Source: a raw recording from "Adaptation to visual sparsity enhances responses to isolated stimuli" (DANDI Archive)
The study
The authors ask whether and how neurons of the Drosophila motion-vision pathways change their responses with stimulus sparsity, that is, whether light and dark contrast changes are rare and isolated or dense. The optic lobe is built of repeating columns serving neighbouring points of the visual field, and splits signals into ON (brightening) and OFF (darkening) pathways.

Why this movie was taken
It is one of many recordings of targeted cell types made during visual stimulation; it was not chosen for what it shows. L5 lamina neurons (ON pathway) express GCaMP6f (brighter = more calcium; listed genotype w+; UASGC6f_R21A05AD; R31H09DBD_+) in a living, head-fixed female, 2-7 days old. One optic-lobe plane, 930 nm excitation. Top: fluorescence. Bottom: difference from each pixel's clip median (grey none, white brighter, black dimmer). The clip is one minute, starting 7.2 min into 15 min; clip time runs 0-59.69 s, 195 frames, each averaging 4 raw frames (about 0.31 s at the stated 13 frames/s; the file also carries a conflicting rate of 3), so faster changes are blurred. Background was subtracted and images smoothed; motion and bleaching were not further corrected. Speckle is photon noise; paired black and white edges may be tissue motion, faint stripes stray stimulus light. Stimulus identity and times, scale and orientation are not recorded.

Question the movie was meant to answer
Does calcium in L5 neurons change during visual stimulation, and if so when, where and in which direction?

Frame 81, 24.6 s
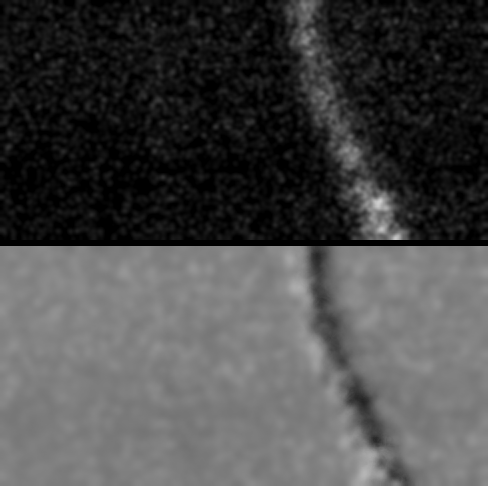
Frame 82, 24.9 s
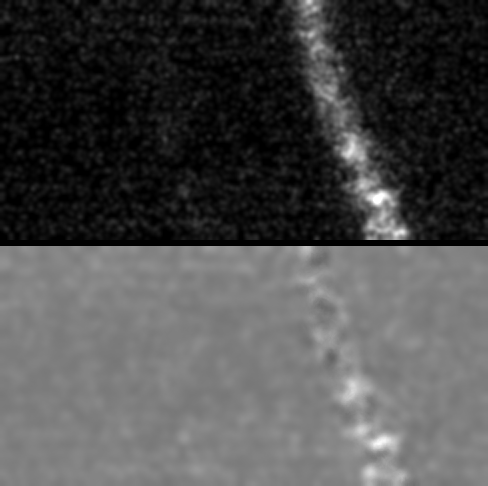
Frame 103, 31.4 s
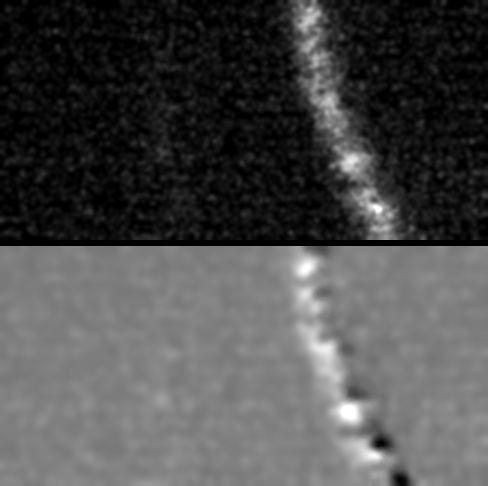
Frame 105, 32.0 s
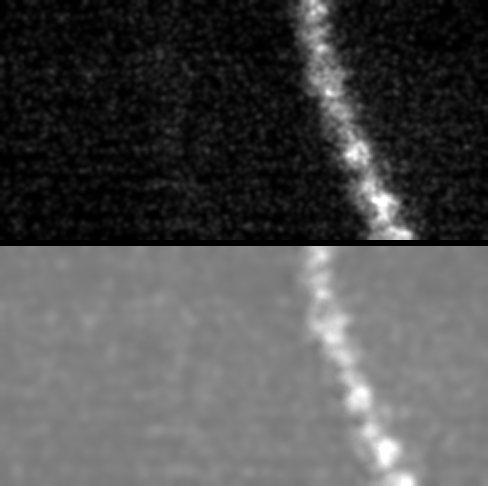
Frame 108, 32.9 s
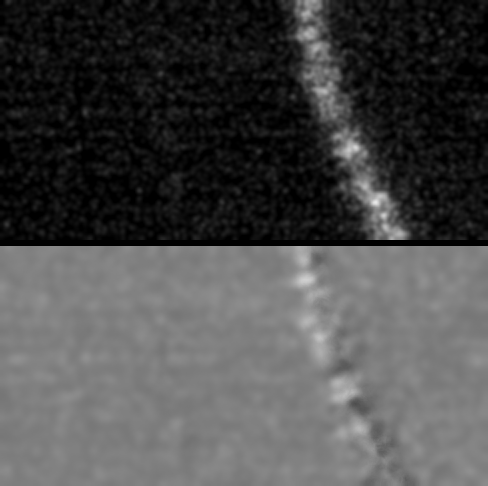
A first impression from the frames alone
L5 calcium switches within about a second to a raised level, holds it about 30 s, then drops back to the original low. Seen: the layer lies below its median before 24.3 s except for brief pulses, is well above it at 25.5 s, stays mostly raised to 54.5 s and is dark again at 56.0 s. The notes measured a more than twofold rise. Arbor pattern and band width are similar in both levels. Established: GCaMP6f decays in about a second or less, so the plateau needs continued or repeated drive. Inference: a roughly 30 s plateau with abrupt edges could be a stimulus block (denser or brighter contrast), or a change in the fly's state. A switch between two levels would matter for a sparsity study, because response gain measured in the two levels could differ.

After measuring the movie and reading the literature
L5 calcium doubles in probable stimulus blocks
In two of three recordings of one fly visual neuron type, calcium across the whole layer nearly doubled within a second and stayed up; stray screen light and a shared 32-second rhythm suggest that the visual stimulus changed then, but no stimulus log was available to prove it.

First, what is missing: no stimulus log, full-length trace, behaviour record or calcium-independent channel was available, so the cause of this step is inferred.

L5 neurons carry lamina signals into the ON pathway. In this clip the L5 layer brightens nearly twofold within about a second at 24.6 s, in 20 of 20 segments along the band, and stays mostly high until 54.5 s. The faint second L5 layer rises too. Pattern, width and position are unchanged, few pixels saturate, and subtracting local background leaves a 1.78-fold rise. Four-frame averaging and smoothing could blur the edges but not create a held doubling. The one-minute excerpt did mislead about the ending: the low at 56 s is a gap of about two seconds, followed by a rise from 57.2 s.

A similar held step appears in 2 of 3 L5 flies, counting this one, though the second is followed for only 6.5 s. In that second fly, display stripes collapse and background fluctuation jumps just as L5 rises. In the main clip, slow background variation shared between tissue-free areas rises at the step. That held in 20 of 20 slow-band versions of the measure, with the change placed at 24.3-24.6 s in 16. The two rises here are 32.5 s apart; a Mi1 recording shows stripe episodes with onsets 32.3 s apart, the complete one about 2.2 s long. This suggests 30 s epochs separated by short intervals.

Several measurements do not fit neatly. Stripe power in the main clip does not change, and faster background bands show nothing in 10 of 10 versions. The slow measure was chosen after others failed, and haze from the brighter tissue is only partly excluded: brightness-matched frames differ in 1 of 3 ranges. In one Mi1 recording stripes vanish without a calcium rise, and another has calcium lows without stripes. The dip at 33.5 s is unexplained. The cross-recording schedule match could be chance about 1 time in 6.

I keep the stimulus-epoch explanation at about 85%, with a change in the fly's state at about 10%. A grey gap, a dense raised block and truly tonic calcium are untested.

The nearest paper opened reports luminance-set plateaus in L1 and L3 terminals (PMC8967382). The source abstract reports sparsity-dependent responses but no mean-level change; the paper was not read. What may be new is small: a held L5 rise of about 1.7-1.9x in two flies at probable stimulus changes. The stimulus log would settle it.

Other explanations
1. State change of the fly (arousal, movement): about 10%. For: layer-wide, abrupt, dips within the plateau, no log or behaviour record. Against: stray-light changes at the step in 2 of 2 stepping L5 movies (weak in the main clip, strong in rec_16123930) and the 30 s + 2 s timing. A state effect on size within a block is not excluded.
2. Focus or depth change: about 3%. Against: same pattern, width and position, both L5 layers double, reversal and recovery within about 3 s. No calcium-independent channel, so not strictly excluded.
3. Stray light counted as fluorescence: about 1%. Ring background rises 6.7 to 9.9 while the band rises 134 to 237; corrected ratio 1.78, and 1.69 in rec_16123930.
4. Display, saturation, splicing: under 1%.

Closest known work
Nearest opened: PMC8967382 (passages): L1 and L3 terminals hold plateau calcium set by luminance over 10 s full-field flashes. Same: sustained, stimulus-set level in lamina terminals. Different: no L5 in the passages read, luminance steps rather than pattern statistics. Left as new: at most an about 1.7-1.9x held L5 rise in 2 flies at probable stimulus changes.
PMC7485980 (passages): serotonin slowly raises L1/L2 calcium; L5 may carry 5-HT7.
PMC6845231 (passages): L5 as indirect L1 route; no L5 recording in passages read.
PMC4331282 (passages): odour/octopamine modulation of a lobula-plate cell; bears on the state rival.
Source paper: no PMC id, abstract only.

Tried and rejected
The shared slow background measure was chosen after three others failed or did not localise in the main clip: stripe power, pixel noise and row spectrum (spectrum peaked at 24.3 s but only 1.11 against a median of 0.83), one-sided slow power (raised, not localised). It was then varied over 5 area pairs and 6 bands: 20 of 20 slow-band versions positive, 10 of 10 faster-band versions negative. It misplaces the change in rec_16123899 (6.5 s), where bright tissue contaminates it. Motion and width as causes rejected. Tenth distinct literature query refused.

